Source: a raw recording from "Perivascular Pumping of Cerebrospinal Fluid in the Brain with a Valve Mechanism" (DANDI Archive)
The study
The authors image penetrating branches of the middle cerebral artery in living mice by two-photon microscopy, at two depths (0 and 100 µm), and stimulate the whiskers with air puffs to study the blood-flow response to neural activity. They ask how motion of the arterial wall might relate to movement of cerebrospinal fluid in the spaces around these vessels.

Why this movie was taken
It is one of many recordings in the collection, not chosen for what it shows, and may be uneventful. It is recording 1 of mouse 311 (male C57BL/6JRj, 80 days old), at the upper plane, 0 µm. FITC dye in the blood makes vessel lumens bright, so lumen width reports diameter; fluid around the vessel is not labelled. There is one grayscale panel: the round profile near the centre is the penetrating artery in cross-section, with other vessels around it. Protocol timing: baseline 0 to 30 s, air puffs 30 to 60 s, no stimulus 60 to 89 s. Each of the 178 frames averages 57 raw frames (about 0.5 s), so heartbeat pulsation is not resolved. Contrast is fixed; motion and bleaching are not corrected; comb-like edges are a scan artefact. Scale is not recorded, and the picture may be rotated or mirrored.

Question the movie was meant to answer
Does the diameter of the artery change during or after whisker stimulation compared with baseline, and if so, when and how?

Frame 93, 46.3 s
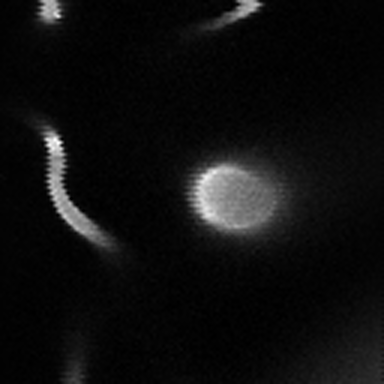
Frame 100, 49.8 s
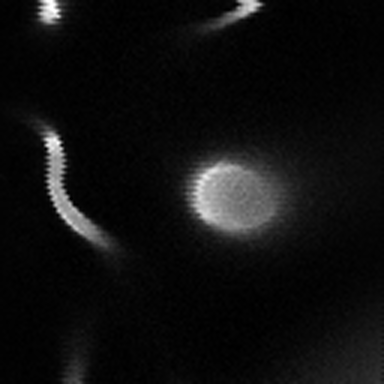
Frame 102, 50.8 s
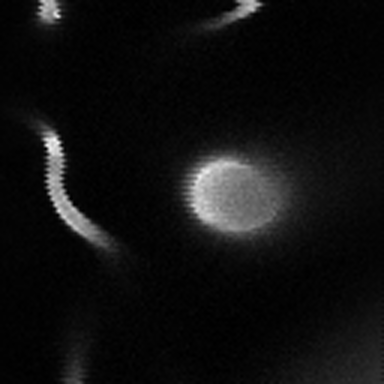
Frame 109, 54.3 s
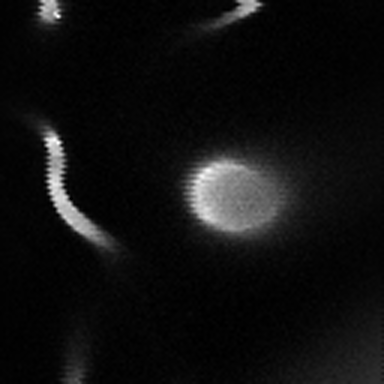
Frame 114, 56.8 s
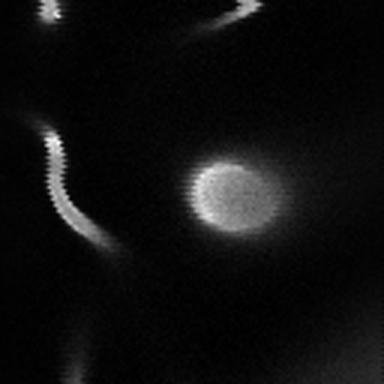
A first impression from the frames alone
The artery dilates a second, full-sized time about 19 s into continuous whisker puffs. Seen: the lumen falls to about 3% above baseline by 47-49 s with the puffs still on, then widens to about 17% by 51.3-51.8 s, as fast as the first rise. A single adapting response, or a peak that decays to a plateau, does not predict this. Established: notes cite work in awake mice (PMC9780254) in which 30 s of puffs gives a late, astrocyte-dependent relaxation at 20-30 s. Here the late event begins slightly earlier and follows near-complete recovery, so it looks like a separate event. The summary says two more recordings from this mouse also redilate during the puffs, which raises the interest. Inference: a delayed astrocyte drive, arousal or whisking bouts, or a slow oscillation unmasked by stimulation could each cause it.

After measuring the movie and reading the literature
Brain artery widens repeatedly during steady whisker puffs
While a mouse's whiskers were puffed for 30 seconds, a brain artery widened by about 12%, almost relaxed, then widened just as much again about 19 seconds in; all six recordings from three mice show some second widening during the puffs, but its size and delay vary, and too few events exist to prove that the puffs cause it.

The artery in this recording dilates twice during the puffs. Its lumen widens to about 12-13% above baseline from 32.3 s, falls to 2-3% by 47-49 s, and widens again from 49.0 s to about 14%, almost as fast. Baseline scatter is 0.9%, three thresholds agree, and a neighbouring capillary stays still, so drift and focus do not explain it. Averaging over half a second could not create it. The first reader missed a third dilation from 60.7 s, just after the scheduled end of the puffs.

A second rise during the puffs occurs in six of six recordings from three mice, but is clear in four. The same vessel repeats it at 48.9 s. Elsewhere onsets are 40.5 to 50.7 s, so there is no shared latency. A rise just after the puffs occurs in three of six.

Does the stimulus cause it? The needed tests, sham puffs and behaviour records, do not exist here. Counting rises gives six later in the puffs in 144 s against three in 180 s of baseline, P = 0.16, so a pooled excess is not shown. Mouse 311 is quiet at baseline, none in 90 s against three in 72 s, P = 0.09. Mouse 309 makes similar waves at rest and shows no excess.

I favour slow dilation cycles started or reset by the puffs, at about 45%. Arousal or running comes next at about 25%: published work reports running at puff onset and offset, and the movies cannot exclude it. Just before the second onset, image motion stays within baseline range, but with a 5 s window one movie, 566, has a larger step than any in its baseline, and capillary correlation is lower than at baseline in four, possibly from slow drift. An astrocyte late phase (about 15%), chance waves and irregular puffs remain. Only the lumen's change is seen; every cellular cause is inference.

The source paper could not be opened and the record does not mention this. The nearest paper that I opened, PMC13138759, already states that constriction-dilation cycles may occur two to three times in 30 s of stimulation, and PMC9780254 shows bimodal dilation to the same stimulus. What is left as new is modest: near-complete recovery, an equally high second peak in single recordings, and a pulse after the puffs in half the movies. This is a clear new case of a known kind, and its dependence on the stimulus is unproven. Sham trials with whisker, pupil and puff-valve records would settle it.

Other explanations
1) Arousal, whisking or running bouts (about 25%). For: PMC9780254 reports that puffs prompt running at onset and offset, which fits the rises just after 60 s in 3 of 6 movies. Image motion is only weak evidence: in the 2.5 s before the second onset nothing exceeds the baseline 95th percentile (6 of 6), but baseline motion is itself large in 620 and 566. With a 5 s window, 566 has a 0.42 px step larger than in any baseline window, and capillary correlation is below every baseline window in the main movie, 588, 585 and 566; the reference is the first 10 s, so slow drift alone could lower it. 588 also shows frame shifts above baseline during its rises (z 3.7 and 4.9 against 2.3), which dilation pushing tissue, or animal movement, could cause. So movement is not excluded. The record does not say whether the mice were awake.
2) Astrocyte-dependent late phase as in PMC9780254 (about 15%). For: second phase within 30 s of puffs. Against: that paper reports progressive increase; here the artery nearly recovers, onset ranges over 10.5-20.7 s from puff start, and similar events occur at rest. Not tested: no calcium signal.
3) Chance spontaneous waves (about 7%), chiefly for mouse 309; pooled count P = 0.16 does not exclude it.
4) Irregular or interrupted puffs (about 6%): only protocol timing is known; could explain 48.9/49.0 s.
5) Focus or motion artefact creating the diameter change (under 2%): stable capillary and agreement across thresholds.

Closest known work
Nearest: PMC13138759 (opened), a model of arteriole dynamics. It states that constriction-dilation cycles may occur two to three times during a 30 s stimulus in awake mice and that in vivo signals show this stepwise behaviour; it also cites secondary dilation 10-15 s after onset following brief activation, and a post-stimulus positive BOLD signal in anesthetized rats. Same: repeated dilation within one 30 s stimulus. Differs: model and reinterpretation of others' data, with smaller constrictions between steps as described.
PMC9780254 (opened passages): penetrating arterioles in awake mice, 30 s whisker puffs; bimodal dilation, late astrocyte-dependent phase, smooth-muscle calcium dips at about 2.5 s and 20-30 s; running at puff onset and offset. Differs: mean diameter climbs progressively.
PMC7410342 (opened passages): model, NO scavenging gives undershoot and 0.1-0.3 Hz oscillation; faster than here. PMC12604857 (opened passages): type-I nNOS neurons and responses to 5 s stimulation; no repeated dilation in the passages read. PMC11023696 (abstract in search only, not opened): vasomotion locked to a 0.25 Hz visual stimulus.
Left as new: the near-complete recovery and equally high second peak in single recordings (main, 588, 567; at small size 585), and the post-puff rise in 3 of 6.

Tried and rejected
Drift, focus or threshold choice as the source of the second rise: rejected. One fixed latency across recordings: rejected, 10.5-20.7 s, although 2 of 2 upper-plane recordings of mouse 311 agree to 0.1 s. Stimulus-only phenomenon: rejected for mouse 309, which has 3 similar rises in 60 s of baseline. Resting rhythm in mouse 311: not found. Pooled excess of later-in-puff rises: P = 0.16 against baseline; 0.045 if late post-stimulus time (62-89 s) is added, but this leaves out an event at 89.2 s in 567, and counting it gives about 0.07 (worked by hand). Off-response as a rule: 3 of 6 movies. My earlier statement that no image motion precedes the second onset in any movie is narrowed: true for a 2.5 s window, not for 5 s in 566.

